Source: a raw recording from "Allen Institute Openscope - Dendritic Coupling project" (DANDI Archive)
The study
Awake, head-fixed mice on a running wheel view Gabor-patch sequences and natural movies to which they were habituated; later sessions violate the patterns. Two depths of visual cortex are imaged together to ask whether coupling between apical dendrites and cell bodies depends on how well input matches prediction.

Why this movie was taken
It is one excerpt of many recordings, not chosen for its content. Female mouse 655580 (Rbp4-Cre;Camk2a-tTA;Ai93, 108 days old), anteromedial visual area; GCaMP6f in layer 5 pyramidal neurons brightens as calcium rises with activity. Left: nominal depth 16 µm, aimed at apical dendrites. Right: 345 µm, aimed at cell bodies. A bright cell can ghost at the same spot in the other panel (crosstalk). Blank screen 0 to 9.9 s, then regular Gabor sequences ('fixed' block, no violations) to 50.1 s: four 0.3 s images plus 0.3 s blank, repeating every 1.5 s. Running speed stays between -1 and 2 cm/s (2.5 s means). 160 frames over 50.12 s, each averaging three raw 9.5 Hz frames (about 0.31 s), so faster changes are blurred. Motion-corrected and denoised by the authors; contrast fixed but separate per panel, gamma 0.7. Scale not recorded; orientation may be rotated or mirrored.

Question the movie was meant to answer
How does calcium activity in each plane behave during the blank screen and during regular Gabor sequences, and is activity in the two planes related?

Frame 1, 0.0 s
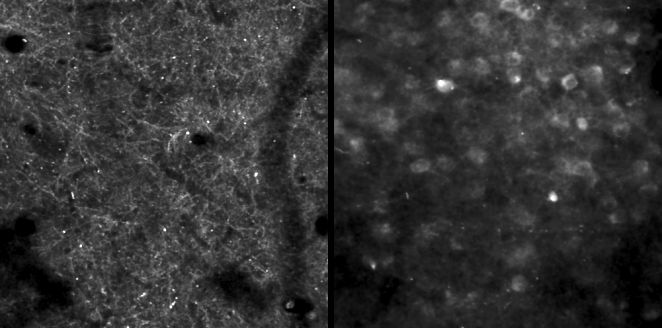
Layer 5 pyramidal neurons are being sampled at their two ends. Their cell bodies lie in the deep plane, and the apical tufts of such cells branch just under the pia, where the shallow plane shows a dense mesh of thin processes and bright puncta, probably dendrites in cross-section, spines or some axonal boutons. Blood vessels carry no GCaMP6f, so they cut dark tracks and holes through this mesh.

From other work, sensory drive arrives largely on basal and proximal dendrites, while feedback from higher areas reaches the tuft in layer 1. Tuft calcium spikes can promote bursts at the soma, and back-propagating spikes can carry somatic activity up to the tuft. The experiment asks whether this coupling depends on how well input matches a learned prediction.

At this moment the screen is blank and the mouse is nearly still, so any activity is spontaneous. Most somata are dim, several as rings because GCaMP6f is largely kept out of the nucleus. A few compact, filled cells are much brighter. They may be firing, or may hold excess indicator that has entered the nucleus, as in unhealthy cells; one frame cannot separate calcium from expression. Nor can it show which tuft belongs to which soma.

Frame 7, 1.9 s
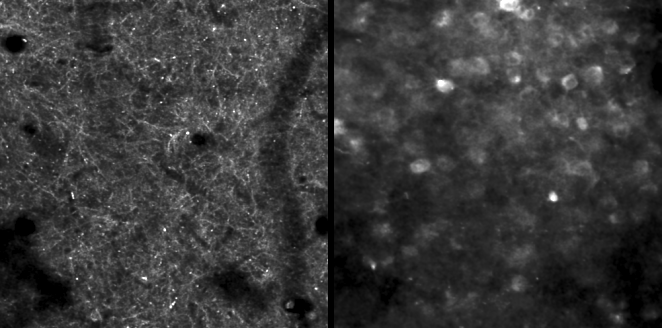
With no stimulus on the screen, layer 5 activity arises spontaneously, and the two planes peak at different times. Near the pia, a forked dendrite and several separate segments fill with calcium together by 0.6 s, are brightest around 0.9 s and fade by 1.6 s. Their shared time course suggests branches of one tuft dipping in and out of the plane, though a few co-active neurons would look similar. Either a tuft calcium spike or back-propagating somatic spikes could produce this.

Among the somata, one oval cell brightens near 0.6 s and dims by 1.3 s, overlapping the tuft event, but one coincidence cannot identify it as the parent. At 1.9 s that cell and several others brighten together, probably a brief population burst, while the shallow plane shows scattered bright puncta but no comparable lit branches. Their tufts may lie outside this thin slice, or the spikes may not have reached it.

The compact bright cells stay nearly constant throughout, which favours excess indicator over firing.

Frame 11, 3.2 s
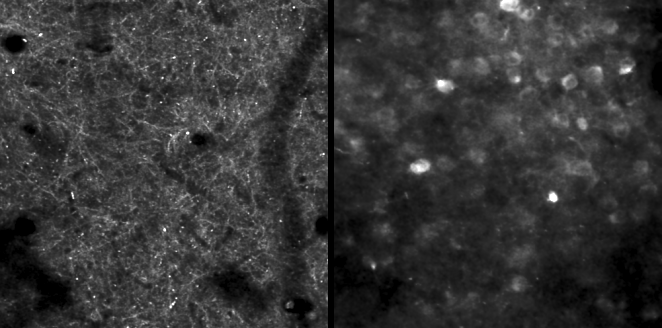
The brief population burst is subsiding, while a few layer 5 neurons keep firing on their own. The diffuse glow between somata, probably out-of-focus cells and neurites, weakens after 1.9 s, and a soma at the plane's edge fades by 2.5 s. The oval cell instead rises at 2.2 s, dips at 2.5 s and climbs again to its brightest at 3.2 s, suggesting separate rounds of spiking whose calcium partly sums. A soma near the opposite edge brightens from about 2.8 s, as does a short process in the deep plane, probably a dendrite whose parent soma is unclear.

Near the pia, a few neighbouring dendritic segments light up at 2.2 to 2.5 s and fade by 2.8 s. They overlap the oval cell's first rise, but no comparable branch accompanies its larger second one. Either those segments belong to another neuron, or its spikes invaded the tuft only the first time; the movie cannot tell which.

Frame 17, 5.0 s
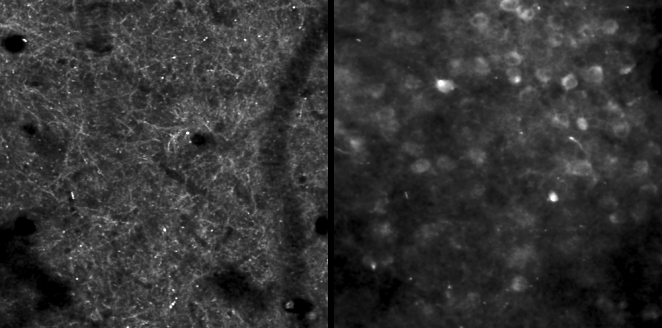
Two sets of layer 5 tuft branches become active in quick succession, still without a stimulus. Segments beside the large vessel and in the lower part of the shallow plane fill with calcium at 3.8 s. As these fade, a separate set of longer branches lights up across the opposite side at 4.1 to 4.4 s, and most of it is gone by 4.7 s. The staggered timing suggests at least two tufts, each active across several branches rather than at single synapses.

Below, the oval cell dips at 3.5 s, fires again at 3.8 to 4.1 s, then falls toward baseline. A soma in the upper group brightens at 4.1 s, and a blurred, probably out-of-focus soma glows at 4.1 to 4.4 s. The blurred cell best matches the second tuft event in time, but with several candidates active together, parentage remains a guess.

A thin process in the deep plane peaks at 4.4 to 4.7 s, and a small soma in line with it brightens with a slight delay, reaching its maximum at 4.7 s and still bright at 5.0 s. The process is therefore probably one of that neuron's dendrites, though one event cannot prove it. No tuft branches remain lit to accompany them.

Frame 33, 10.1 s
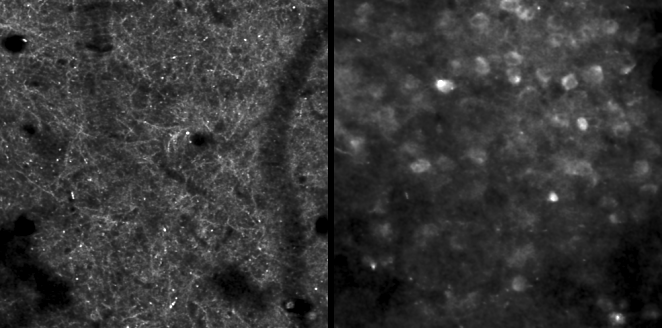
Layer 5 activity stays sparse through the rest of the blank, and a few somata become brighter just as the Gabors begin. The oval cell stays near baseline, but one of the compact, filled cells brightens by about 40%, peaking at 6.0 s and falling by 6.6 s, while the other compact cells hold steady. A compact, filled cell may therefore carry excess indicator and still show calcium transients, probably from spiking. A few shallow puncta brighten with it, but no branch set lights up, so this somatic event lacks a clear tuft counterpart in the imaged slice.

The thin deep process dims from 5.0 s and is near its baseline by about 7 s, while the small soma in line with it recovers more slowly. That is slow for GCaMP6f after a brief burst, so the neuron probably kept spiking or cleared a large calcium load.

At 10.1 s, just after stimulus onset, the oval cell, one soma in the upper group and a corner cell are brighter than at 9.1 s. A visual response is plausible, but the oval cell fired repeatedly and the corner cell fired near 6.6 s during the blank, so chance remains possible. The shallow plane shows no matching lit branches; later repeats can test whether these cells follow the sequence.

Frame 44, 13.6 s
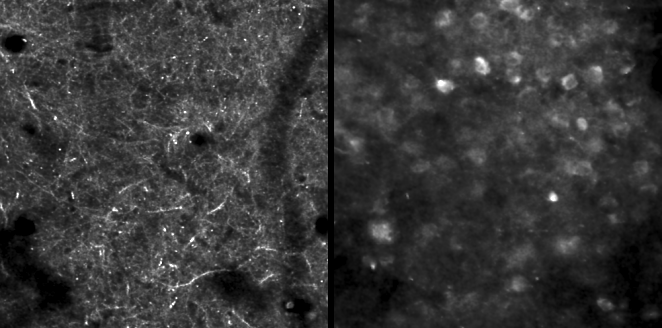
Layer 5 cells do not simply follow the Gabor cycle in these first sequences; instead, tuft activity builds into one broad event during the third. The oval cell peaks at 10.4 s, fades by 11.3 s and shows no comparable rise in the second sequence; since it also fired during the blank, the case for a visual response is weak. A few short tuft segments lit at 10.4 to 10.7 s are likewise quiet at similar phases of the next sequence (12.0 to 12.3 s).

At 12.3 to 12.6 s a different set of short segments, beside the upper part of the large vessel and at the upper edge, flashes together with a small soma near the upper edge. One sample later an oval soma in the upper group fires, peaking at 13.2 s, as does another soma near a lower corner, with no branches lit at 12.9 s.

By 13.6 s both are dimming as many dendritic segments fill across the lower half and one side of the shallow plane, including one long branch. A blurred lower soma had begun rising with a few of these segments at 13.2 s; a second blurred soma and one near the upper edge join at 13.6 s. This spread suggests several tufts active together. The blurred cells are better-timed candidate parents, but neither back-propagation nor tuft-driven bursting can be singled out at this sampling.

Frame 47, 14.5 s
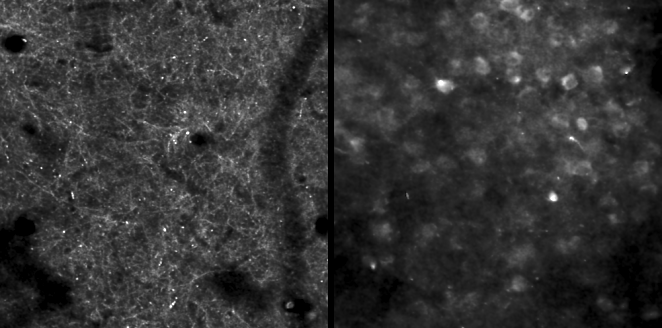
The broad tuft event ends within about 0.6 s, but not as one synchronous unit. At 13.9 s, as several segments lit at 13.6 s begin to dim, a branch beside the upper part of the large vessel and short segments across the vessel's lower part become brighter. The long branch stays bright through 13.9 s, is faint by 14.2 s and has merged into the background by 14.5 s. This staggering favours several tufts over one.

The two blurred somata now separate in time: one is already fading at 13.9 s, while the other is brightest then and fades by 14.2 s. The second is therefore a candidate partner for the late segments, but only by timing. The fast decay fits GCaMP6f after brief spiking, without a sustained plateau.

At 14.5 s, just into the fourth sequence, a short process lights up in the deep plane. It is the process that was active at 4.4 to 4.7 s during the blank, and the small soma in line with it is only starting to brighten. It has no matching tuft branches, and a process that also fires without a stimulus cannot be tied to the Gabor by one event.

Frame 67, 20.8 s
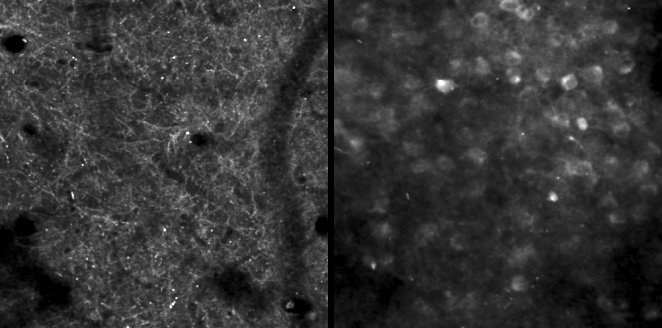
Layer 5 activity falls back to small, scattered events during the next four Gabor sequences, with nothing like the broad tuft event at 13.6 s. The clearest repeating element is the short deep process, which holds high calcium at 14.5 to 15.4 s, is dim at 16.7 to 17.7 s, and lights up again at 18.9 s and at 20.2 to 20.5 s. The small soma in line with it brightens each time, often a sample later, so the process is probably a dendrite of that neuron. Two of these events sit close to a sequence start, but the starts at 15.9 and 17.4 s have none and the last one begins before the 20.4 s start, so the neuron does not follow the Gabor in any simple way.

Near the pia, short forked segments brighten at 15.1 s, and two compact patches flash at 16.4 to 17.0 s and are gone by 17.7 s. No soma rises strongly with the patches, so they may be local dendritic activity or parts of a tuft whose parent lies outside the deep field. Conversely, a lower-corner soma fires at 17.7 s and an isolated upper-corner soma at 19.5 to 19.9 s, without extensive tuft activation. The compact, filled cell that peaked at 6.0 s also rises modestly at 18.6 to 18.9 s; the oval cell does not.

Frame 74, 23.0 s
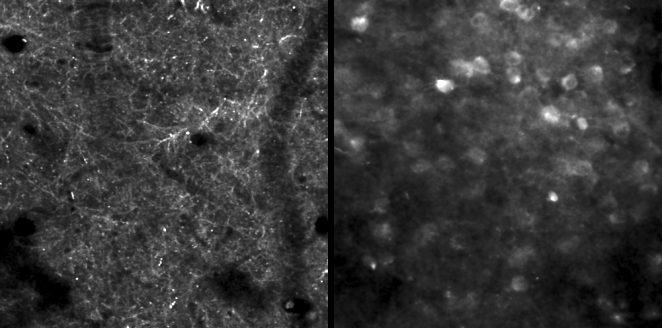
A second broad tuft event starts abruptly, together with a burst in several layer 5 somata. The shallow plane shows no comparable event from 20.8 to 22.7 s. At 23.0 s a long branch and its side branches beside a small vessel, segments toward the large vessel and others at the upper edge all hold high calcium. Their wide spread probably reflects several tufts. The segments at the upper edge and beside the upper part of the large vessel are the ones that flashed at 12.6 s, and the small soma near the upper edge brightens with them again, which makes it a candidate parent.

Below, blurred somata in the upper group begin brightening at 22.7 s, one sample before the branches. By 23.0 s they are brighter, joined by an isolated soma near the upper corner, which had already fired alone at 19.5 s, and a rounded one beside a compact bright cell. This last soma sits under a lit branch, but its round shape argues against crosstalk alone. A somatic lead would fit back-propagation, but parentage is unknown and one sample is too coarse.

The previous sequence at nearly the same phase (21.4 s) was quiet, so this is not a fixed Gabor response; shared internal drive is possible. The short deep process fades after 20.8 s.

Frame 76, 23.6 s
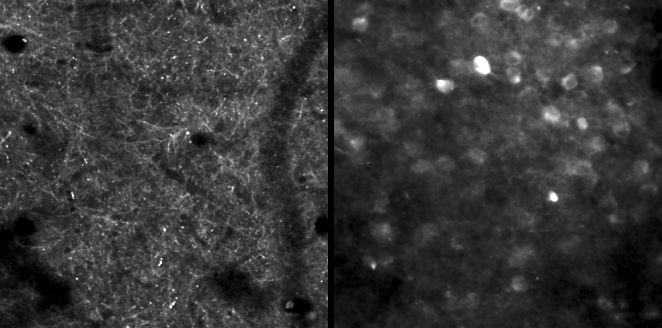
One layer 5 neuron goes on to a much stronger event while the tufts and most other somata recover. In the upper group, the oval soma that fired at 12.9 to 13.2 s, only a moderate ring at 23.0 s, is intensely bright at 23.3 s and stays so at 23.6 s, probably reflecting a burst of many spikes. Its centre is now filled, through out-of-focus cytoplasm or calcium signal in the nucleus. A thin process, probably a proximal dendrite, becomes visible beside it.

Its blurred neighbour fades from 23.3 s and the isolated corner soma by 23.6 s. Near the pia, the long branch weakens at 23.3 s and is largely faint by 23.6 s, leaving some side branches beside the small vessel, while a short segment at the far edge is bright at 23.3 s and about half as bright at 23.6 s.

The strongest somatic calcium therefore follows the tuft peak. The same order held before: segments beside the upper part of the large vessel led this soma's burst by one sample at 12.6 s and again at 23.0 s. Tuft-driven bursting would fit, but this neuron's tuft may lie elsewhere, and slow indicator summation could delay its peak. The soma began to rise by 22.7 to 23.0 s, before the sequence boundary near 23.4 s, so the new first Gabor cannot have started it; the sample with the steepest rise straddles that boundary, so a visual contribution is not excluded.

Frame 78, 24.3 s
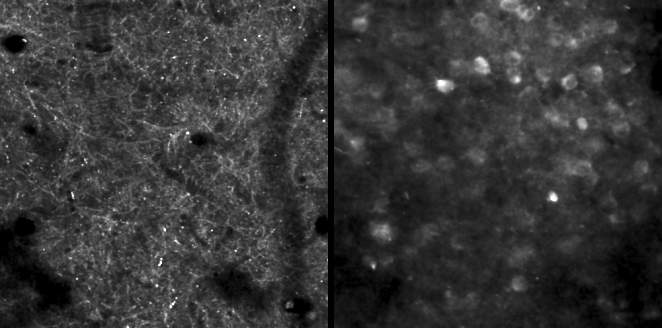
The intense somatic burst is ending, and a different layer 5 neuron becomes active as it does. The oval soma of the upper group dims in two steps, at 24.0 and 24.3 s, and its proximal process fades with it. Calcium clearing this quickly fits GCaMP6f after spiking stops or slows sharply, rather than a sustained plateau. The rounded soma beside the compact bright cell also declines, and is only a diffuse patch by 24.3 s. One compact cell itself rises at 23.6 to 24.0 s and falls by 24.3 s, so it too shows small calcium changes.

The blurred lower soma that was active at 13.2 to 13.9 s brightens again at 24.0 s and stays bright at 24.3 s. Near the pia, a dendritic segment at the far side from the large vessel and several short segments in the lower half light up with it at 24.0 s and are weaker by 24.3 s. These same segments lit with this soma at 13.2 to 13.6 s and at no other time so far, so they are strong candidates for branches of its tuft, although two shared events could still come from common drive. A short segment near the lower end of the large vessel appears only at 24.0 s. Some side branches at the small vessel outlast the fading somata, so dendritic and somatic recovery do not match one-to-one.

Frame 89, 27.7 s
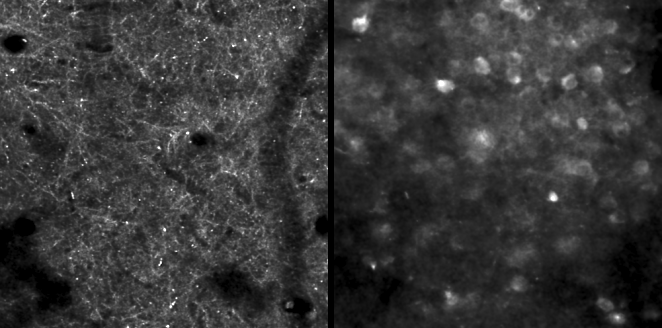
After about a second of near quiet, several layer 5 neurons fire again, and this time somatic calcium clearly rises before most of the tuft activity. The blurred lower soma is recovered by 24.9 s and the upper-group oval cell mostly so; at 25.5 s the isolated upper-corner soma fires briefly, along with a diffuse deep patch that is probably out-of-focus activity.

At 27.1 s the isolated upper-corner soma, a soma near the lower edge and one in the lower corner brighten, all of them further by 27.4 s. By 27.7 s the corner cells remain bright, a neighbour of the lower-corner cell has joined, and a large blurred cell, probably out of focus, has appeared mid-field. Only then do many short tuft segments light up, mainly on the side away from the large vessel, with a curved one by the small vessel.

This order fits back-propagation for some cells, though parentage is unknown and the late blurred cell is an equally good partner for the segments that appear with it. The upper-corner soma fired at nearly the same sequence phase at 25.5 and 27.1 s, but it also fired at other phases (19.5 s with 20.4 s quiet, 23.0 s), and the other two somata were quiet at 25.5 s, so none of them responds reliably to each Gabor cycle.

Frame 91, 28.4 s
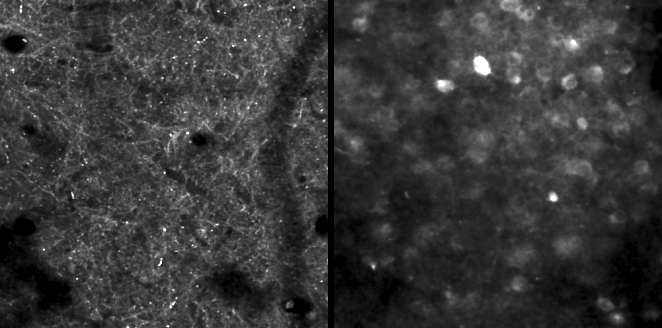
One layer 5 neuron again outlasts a broader event, moving to a strong burst as most other somata recover. In the upper group, the oval soma that burst at 12.9 and 23.3 s is moderately bright at 27.7 s, then climbs steeply through 28.1 and 28.4 s. Its nuclear region is masked and a short proximal process appears, as expected if many spikes add up their calcium. The small soma near the upper edge also rises and stays up.

The isolated upper-corner soma drops by 28.1 s, the lower-edge and mid-field blurred cells fade over both samples, and the lower-corner cells change little or decline slowly. Near the pia, segments far from the large vessel weaken, but those beside its upper part and at the upper edge light up at 28.1 s and lose more than half their signal by 28.4 s. These are the segments lit at 12.6 and 23.0 s. Each time they light, the small upper-edge soma rises with them and the oval soma bursts in the same sample or the next, so either may own them, or all may share one input.

The oval soma's three bursts each steepen within about 0.3 s of a sequence start (12.9, 23.4 and 27.9 s), but most sequences between pass without one, so a reliable Gabor response remains unsupported.

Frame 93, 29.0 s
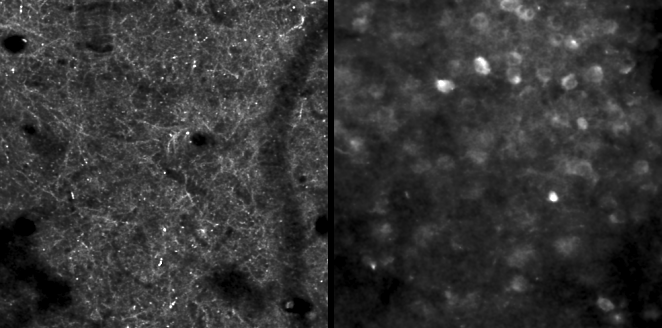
The strongly bursting layer 5 neuron is now recovering, while a tuft branch becomes active without a clear somatic partner. The oval soma of the upper group is still intense at 28.7 s but dimmer by 29.0 s, when darker structure reappears inside it as the calcium signal falls, so the burst has probably ended or slowed sharply. The smaller soma near the upper edge is also below its 28.4 s peak, though it stays raised, and the blurred mid-field cell sinks further toward background. The neighbouring compact cell barely changes.

Near the pia, a branched dendrite beside the upper end of the large vessel begins to light at 28.7 s and is brightest at 29.0 s, having been inconspicuous at 28.4 s. It brightens as the oval soma dims, so simple back-propagation of that cell's main burst fits poorly. It may belong to a neuron whose soma lies outside the deep plane, or reflect local tuft activity. Two samples cannot separate these, or show a link to the Gabor.

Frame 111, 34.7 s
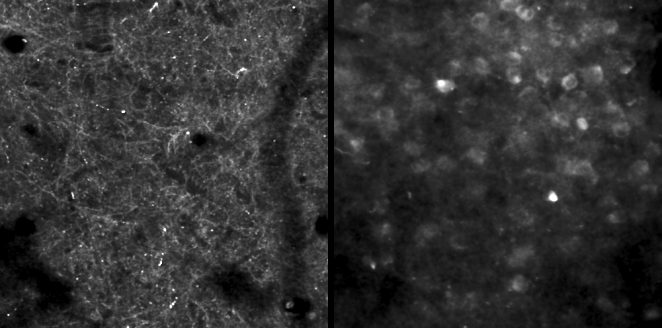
Layer 5 activity returns to smaller events, some of which pair the same cells and branches as before. The oval upper-group soma is back to a faint ring by 29.9 s. At 29.3 s a new tuft branch in mid-field lights up as the small upper-edge soma brightens again, a coincidence seen once. A lower-corner soma, still moderately bright at 29.0 to 29.9 s, is intense at 30.6 to 30.9 s and nearly recovered by 31.8 s, consistent with a brief burst of many spikes. No comparable tuft branches accompany it, so its tuft may lie outside the slice or may not have been strongly invaded.

At 32.5 s the blurred lower soma that peaked at 13.9 s brightens with two tuft segments that also lit then. At 33.4 to 33.7 s the blurred mid-field cell glows again, as at 27.7 s, and several short segments that accompanied it then light up too. Such repeats make these segments plausible branches of those cells, though shared drive could also pair them.

At 34.4 to 34.7 s separate segments at the upper edge and beside the large vessel light up, while the only clear somatic rise is in one compact, filled cell. That cell also rose through 30.6 s while the other compact cells held steady, so it is not inert. Those segments were quiet at nearly the same sequence phase (31.8 s), arguing against reliable Gabor locking.

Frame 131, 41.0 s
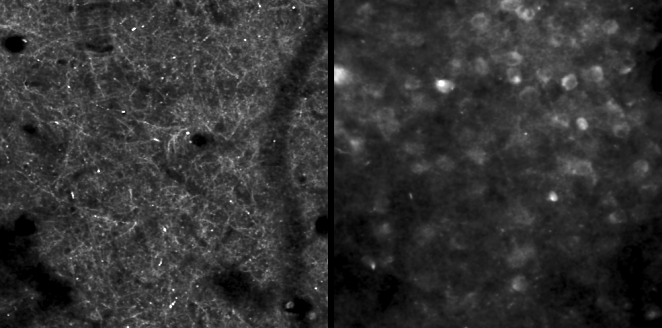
Layer 5 neurons fire mostly one after another, interrupted by two multi-branch tuft events with only weak somatic counterparts. At 35.0 to 35.3 s branches in an upper corner and in mid-field fill with calcium, about as extensively as the tuft event at 27.7 s, and are mostly gone by 35.6 s. Below, only two blurred cells and a soma above a compact bright cell rise modestly. The isolated upper-corner soma fires at 35.9 s, after the branches have faded.

At 36.6 to 36.9 s the oval cell that was so active during the blank bursts again and is almost recovered by 37.5 s, with no comparable tuft branches.

At 38.5 s several segments light up, including the one beside the large vessel seen at 34.7 s and a long branch on the vessel's far side. The deep plane shows only a diffuse glow and a rise in a compact cell, so the parents may lie outside the field. An edge soma then peaks at 40.0 s, dips at 40.7 s and is intense again at 41.0 s, suggesting two rounds of spiking; some lower tuft segments appear at 40.7 to 41.0 s, and only timing relates them.

The oval cell is quiet at 40.0 s, near the phase of its 36.9 s burst, and the edge soma does the reverse, again arguing against reliable Gabor locking.

One compact cell is dimmer by 41.0 s after its rises at 34.4 and 38.5 s, while the others hold steady, so its calcium probably changed rather than the focus.

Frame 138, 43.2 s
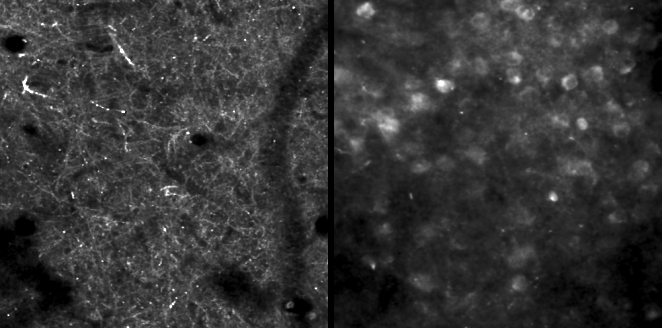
A third broad tuft event begins, again alongside several layer 5 somata. At 43.2 s a forked dendrite, a long branch in the upper part and a curved segment near the small vessel abruptly fill with calcium. An upper-corner soma starts rising at 42.9 s, while two blurred cells or clusters appear only with the branches. This corner soma is a close neighbour of the one that fired with the 23.0 and 27.7 s events, which itself stays dim now, so different corner cells join different events. The faint thin trace in the deep plane at the fork's position is probably crosstalk.

Beforehand, activity was again sequential. The edge soma peaks at 41.3 s and decays, and the oval cell flashes at 41.9 to 42.2 s. At 42.6 s short tuft segments across the lower part light up together with a blurred lower soma, then fade by 42.9 s, so a smaller tuft event precedes the broad one by two samples. A beaded process stays active from 41.9 s, separately from these.

The broad event follows sequence onset, but 41.6 s, close to the same phase, was quiet, so reliable Gabor locking remains unsupported.

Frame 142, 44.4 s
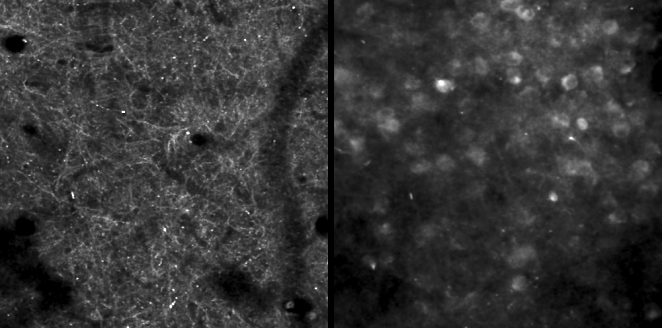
The third broad tuft event winds down in about a second, with its somatic and tuft signals recovering out of step. The upper-corner soma is already dimming at 43.5 s while the forked dendrite and long upper branch stay bright, so a tight one-to-one link with those branches is less certain, though dendritic calcium may simply clear more slowly. The larger blurred cluster instead climbs to its peak at 43.5 s, is still bright at 43.8 s as the branches fade, and dims through 44.4 s. A ring beside a filled patch then emerges, suggesting overlapping cells. Its late peak could reflect continued spiking or summed calcium, and its course matches the fork better than the corner soma's does.

A few short tuft segments flash only at 43.8 s, again favouring several tufts over one. The deep trace at the fork's position fades with the fork, supporting crosstalk.

At 44.4 s the short deep process that was active in the blank and between 14.5 and 20.8 s lights up again, with the small soma in line with it just starting to rise and no matching tuft branches. It coincides with a sequence boundary, but most boundaries pass without it, so this does not show Gabor locking.

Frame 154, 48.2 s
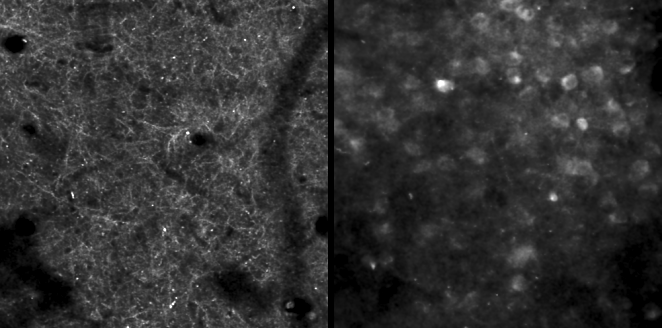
Layer 5 activity falls back to a low level after the third broad event, and over these two and a half Gabor sequences no new extensive set of tuft branches lights up. The short deep process peaks at 44.8 s, together with the small soma in line with it, and both fall through 45.1 s and are faint by 45.7 s. The process does not relight at 47.6 s, just after a new sequence starts, so its activity at the earlier boundary was not a reliable Gabor response. The larger blurred cluster recovers too. Near the pia, a beaded process loses its bright puncta more gradually, by about 47.0 s.

A soma beside a compact bright cell rises modestly at 46.3 s. A blurred lower cell, probably out of focus, builds through 47.0 s, peaks at 47.3 s and eases from 47.6 s. Its rise begins before the sequence onset near 47.4 s, so that onset cannot have started it. Neither somatic event has a clear tuft counterpart, though their tufts may lie outside the slice.

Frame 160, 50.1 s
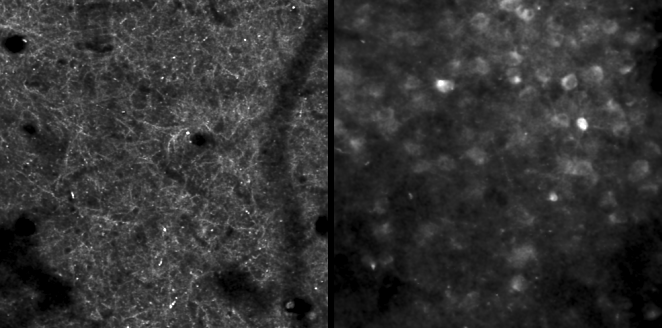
Two layer 5 neurons show different firing patterns as the movie ends. A soma in the upper group flashes at 48.5 s, has mostly recovered by 49.2 s, flashes again at 49.5 s and is nearly back to baseline by 50.1 s, suggesting two brief bursts. They fall at different points in the Gabor sequence, and the first precedes the onset near 48.9 s, so the pair is not locked to the sequence. A few shallow puncta between the small and large vessels may brighten with it, but too weakly to establish a partner.

One of the compact, filled cells, the one that peaked at 6.0 s, instead climbs from about 49.2 s to its brightest level of the movie at 49.8 s and holds it at 50.1 s, as its thin process stands out. The other compact cells hold steady, so axial movement is unlikely; calcium is probably accumulating over repeated spikes. Near the pia, only short segments light up at 49.5 to 50.1 s, so no broad tuft event accompanies this rise in the imaged slice.

